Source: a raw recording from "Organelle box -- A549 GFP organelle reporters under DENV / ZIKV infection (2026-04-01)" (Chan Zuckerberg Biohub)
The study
Live A549 human lung adenocarcinoma cells, each well carrying one GFP-tagged organelle marker (SEC61B, TOMM20, EEA1 or CLTA), were imaged in 3D every 6 h on a spinning-disk confocal, in uninfected, Dengue-infected and Zika-infected wells. With TOMM20 there are 6 uninfected, 17 Dengue and 16 Zika fields.

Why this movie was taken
It is one field of the uninfected control, well B2, a baseline for the infected wells; it was not chosen for any event. Left panel: GFP-TOMM20 (mitochondrial outer membrane), a maximum projection that may not span the cells' whole depth, reduced in size, gamma 0.7, brightest parts may saturate. Right panel: label-free phase of the same field, one plane, reconstructed from brightfield. Scale 0.352 µm per pixel, so each panel is about 210 µm wide. Only 4 frames, at 0, 6, 12 and 18 h after the first frame; cells can move, divide or detach unseen between them. Contrast is fixed; bleaching, drift and focus are not corrected. The virtual-stain nucleus and membrane channels are not shown. Fields of one well may overlap and are not independent replicates.

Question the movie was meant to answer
Without virus, what do the mitochondrial network and the cells look like over 18 h, and what, if anything, changes?

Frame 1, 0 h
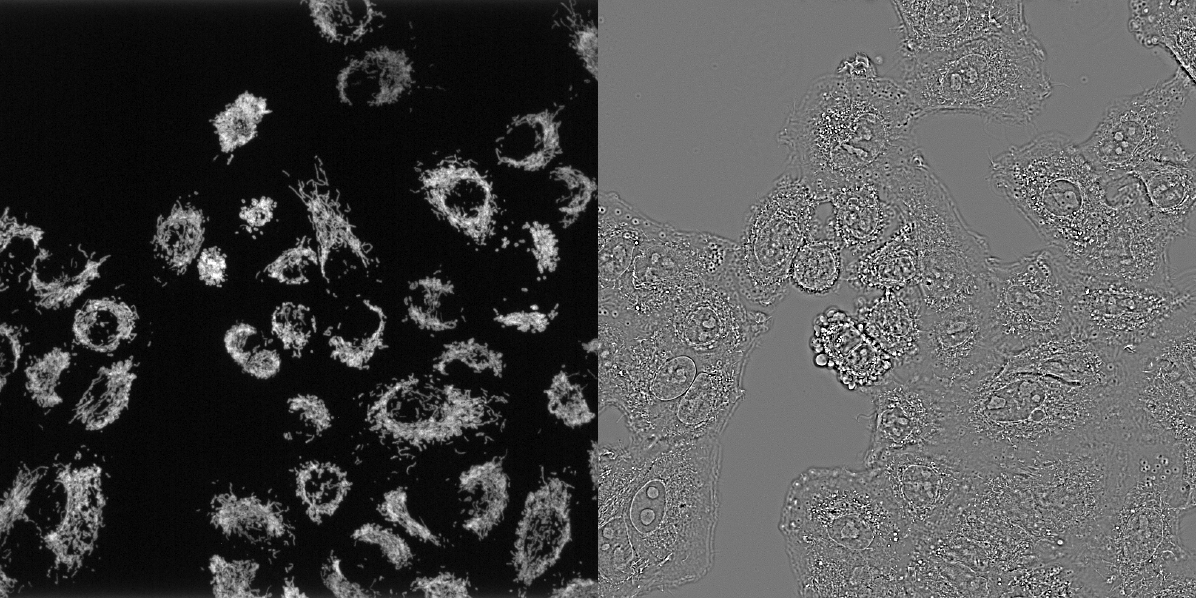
These A549 cells, an epithelial-like line from a lung adenocarcinoma, carry GFP on TOMM20, an outer-membrane receptor that helps bring nuclear-encoded proteins into mitochondria. The tag therefore outlines the organelle but does not report its membrane potential or respiration. In mammalian cells generally, mitofusins and OPA1 fuse mitochondria, DRP1 divides them, and microtubule motors spread them from the nucleus. Flaviviruses have been reported to shift this balance, toward elongation or fragmentation depending on the study, so this uninfected well shows how much the network varies and drifts without virus.

The cells form flat, touching islands with free edges facing bare substrate, so they still have room to spread and divide. Most gather their mitochondria around the nucleus, as rings or one-sided crescents, leaving the outer cytoplasm sparsely filled. Network shape already varies: one cell between the islands holds long, aligned tubules, while two small neighbours hold short, rounded mitochondria, one of them in a compact, rounded cell. Fragmentation alone therefore cannot be read as infection. Beside the central gap, a rounded, strongly blebbed cell or pair contains a dense crescent and a ball of mitochondria; it may be finishing division or dying, and one time point cannot decide.

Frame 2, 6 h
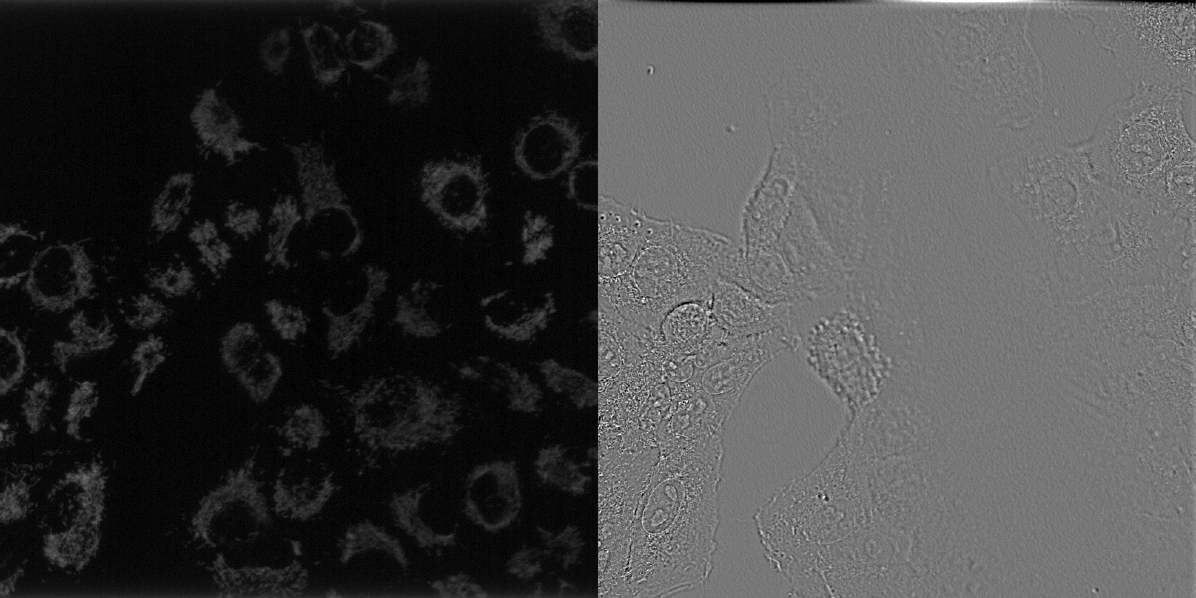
The cells stay attached and keep rearranging, with no sign of collective stress where phase can be read. GFP-TOMM20 falls about sixfold in every cell, as much where phase is sharp as where it is blurred, and the mitochondria keep much of their fine outline. Cells are unlikely to shed the receptor this evenly, and defocus alone would blur more than dim, so a loss of light in this one exposure, with some blur, is likelier; tubule length and TOMM20 amount cannot be compared with 0 h.

Mitochondrial position is still readable. The large central cell keeps its broad perinuclear network, while some neighbours now carry rings or differently oriented crescents, probably as motors, nuclear movement and crawling reposition the organelles. The islands already touched above the central gap at 0 h; cells now fill that junction and push the top of the gap downward, toward the blebbed cell. In the left island, a rounded cell touches a compact neighbour at a small contact, and several small mitochondrial clusters lie around them where fewer lay before, perhaps from a recent division or from migration.

The blebbed cell or pair remains beside the gap and its surface is still knobbly, but its mitochondria now form looser, adjoining arcs. Six hours is long for a normal mitotic exit, which weakens that reading of one division, yet it has not disintegrated, so death is not established either.

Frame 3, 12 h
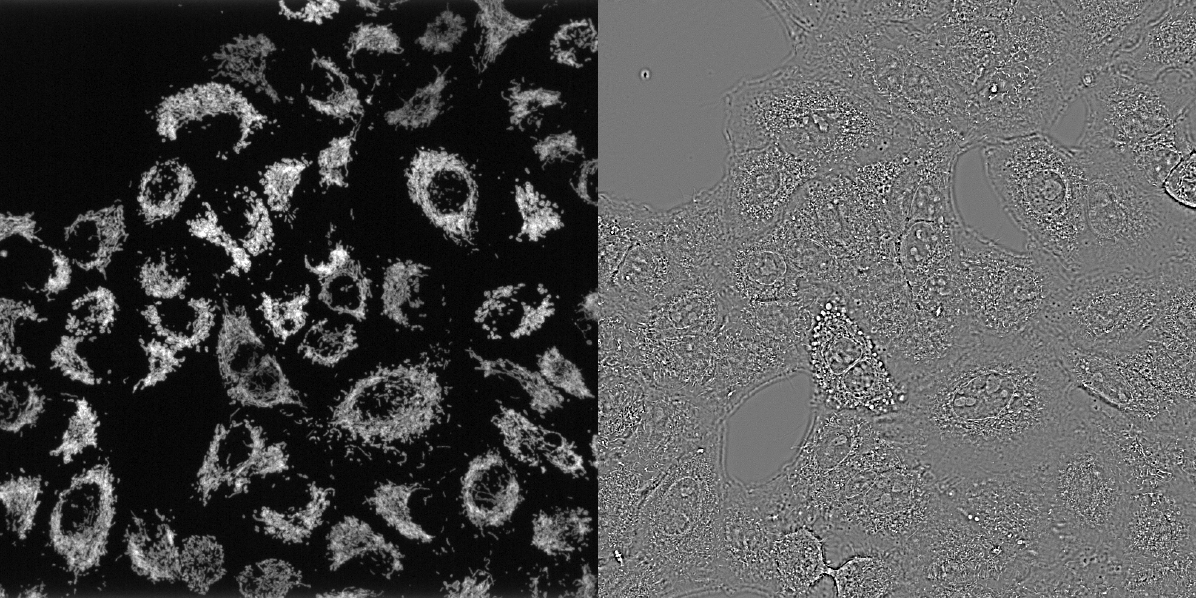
The uninfected cells have kept spreading and dividing toward a near-continuous sheet: the central gap is now closed off below and down to roughly a quarter of its visible 0 h area, and cells have filled in along the upper bare area. Near the bottom, two rounded cells are joined only at a narrow waist, each with its own compact mitochondrial disc, so they are probably daughters late in cytokinesis or just past it.

GFP-TOMM20 is back to its 0 h brightness per cell, so the 6 h dimming was neither lasting TOMM20 loss nor bleaching. Neighbours differ strongly. Many cells hold short or rounded mitochondria with outlined rims, consistent with fission outpacing fusion or with swelling, while others keep long tubules. A549 cells are known to carry swollen mitochondria beside tubular ones in ordinary culture, more so in glucose- and glutamine-rich medium (PMC7993880), so this need not mean damage. Crowding, cell-cycle stage, tag level or light stress could contribute, but the unreadable 6 h frame hides when this arose.

The blebbed cell or pair has elongated, with long filaments arranged around two nucleus-like areas pressed against each other. This argues against advanced death and suggests a binucleate cell or close daughters; its "blebs" may partly be vesicles or droplets.

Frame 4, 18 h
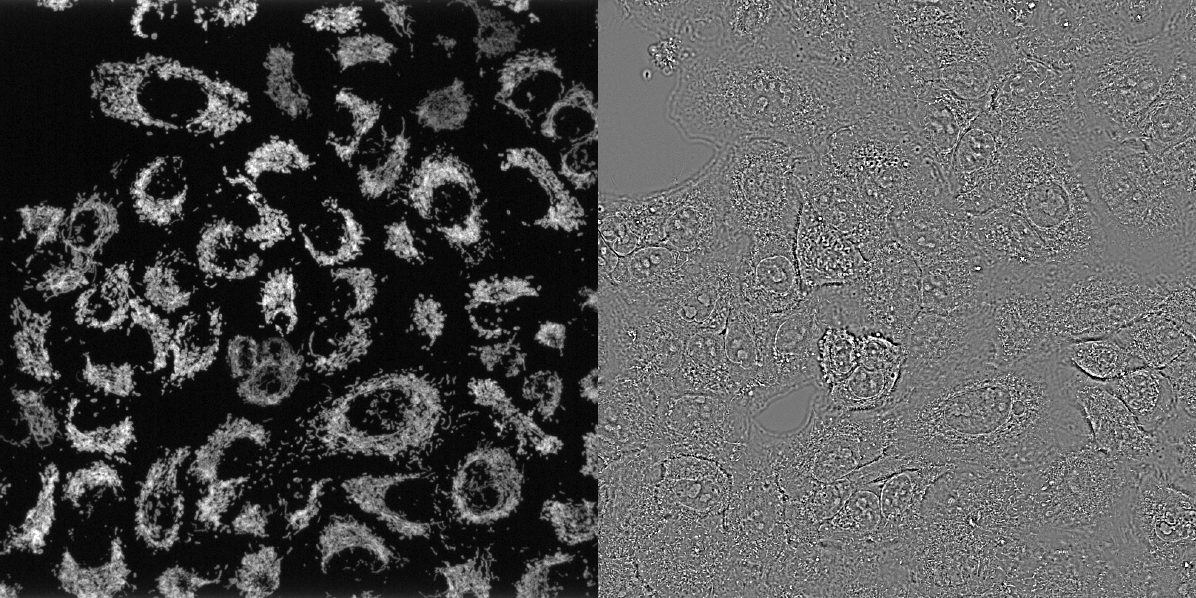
The uninfected cells have kept closing the sheet: the upper-right gap is sealed, the central one is a small wedge, and the large cell at the upper-left edge has advanced about 20 µm into bare space while its mitochondria changed from a crescent to a ring. No rounded cells remain where the joined pair lay; two flat cells' mitochondria now occupy that place, which fits daughters that have respread, although six unseen hours leave their identity open. On the right, several small cells now have sharp borders, probably from crowding, retraction or recent division.

Short rods and hollow-looking rounded mitochondria persist in many cells, beside neighbours with longer tubules. Because TOMM20 coats the surface, visible rims fit widened mitochondria. They do not look more extreme overall and their cells remain attached, so ordinary A549 variation, a sustained shift in shape or mild stress fits better than collapse.

The "blebbed" cell or pair has contracted into three rounded lobes, each with a nucleus-like area and dim filaments curving around it. Only two such areas were visible at 12 h, so a third may have been hidden, divided off from one of them, or belong to a neighbour that joined; it may be a multinucleate cell or a tight cluster, perhaps after abnormal division. Its intact filaments still argue against advanced death.

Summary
These uninfected A549 cells crawl, spread and divide while rearranging a mitochondrial network that, in mammalian cells generally, is shaped by fusion, fission and microtubule transport. At 0 h they formed islands around bare gaps, with mitochondria in perinuclear rings or crescents and a mixture of long tubules and short forms. By 6 h, cells had filled the junction above the central gap and crescents had reoriented, but GFP-TOMM20 dropped about sixfold in all cells and phase detail faded over much of the field, a fault of that exposure rather than of the cells. By 12 h the signal per cell was back to its 0 h level, which excludes lasting TOMM20 loss or bleaching. The gaps had narrowed, two rounded neighbours joined at a narrow waist looked like recent daughters, and many cells held short or rounded, rimmed mitochondria. By 18 h the sheet was nearly continuous apart from the upper-left free edge and a small wedge, and the presumed daughters had apparently flattened. Mixed mitochondrial shapes persisted without general collapse. One knobbly cell or cluster changed from a rounded body at 0 h to an elongated form with two nucleus-like areas at 12 h and three lobes at 18 h.

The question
Partly answered. Without virus, the cells remained attached and filled most of the open space: bare substrate fell from about a quarter of the field at 0 h to a tenth at 12 h and a few percent at 18 h. Mitochondria stayed mainly perinuclear (0, 12 and 18 h). Crescents and rings changed orientation, and short or swollen-looking mitochondria became more apparent by eye at 12 and 18 h than at 0 h, although long tubules persisted in some cells. Field-wide shape measures changed only slightly and separate the two forms poorly, so the size of that shift is uncertain. Other uninfected fields of the same well also show rimmed, short mitochondria, in one case already at 0 h, and A549 cells carry swollen mitochondria in ordinary culture (PMC7993880). Fragmentation, swelling or perinuclear gathering alone therefore cannot identify infection. The 6 h frame supports cell position and coarse mitochondrial arrangement, but not tubule length or TOMM20 amount; two other uninfected fields of the well did not dim at 6 h. Focus differences also limit comparison among the sharp frames. Six-hour gaps hide most divisions, and fields from one well cannot establish the normal range or a cause.

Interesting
1. Several dim GFP-TOMM20 cells keep fine filaments at 12 and 18 h, while many bright neighbours hold short, rimmed mitochondria. High tag expression might alter shape, though cell thickness or focus could produce the same pattern. Across all cells brightness did not predict tubule length, but that measure was weak, so confidence is low. Compare per-cell GFP with tubule length in 3D, and check untagged cells using a different mitochondrial stain.

2. Short, rounded mitochondria become more apparent as the sheet fills. Crowding, medium depletion, cell cycle or light exposure could shift fission or cause swelling. Confidence in the change is low to moderate, and in its cause low. Vary seeding density, glucose and glutamine supply, and exposure separately, then measure DRP1 recruitment, mitochondrial width and membrane potential.

3. The knobbly cell or cluster shows two nucleus-like areas at 12 h and ends with three lobes, each bordered by dim filaments. It could be multinucleate after failed or multipolar division, a pair of which one divided, or simply three close cells. Its persistence is clear provided the same cell was followed, but its identity is uncertain. Image DNA and membrane every 5–10 minutes, and examine the unshown nucleus and membrane channels.

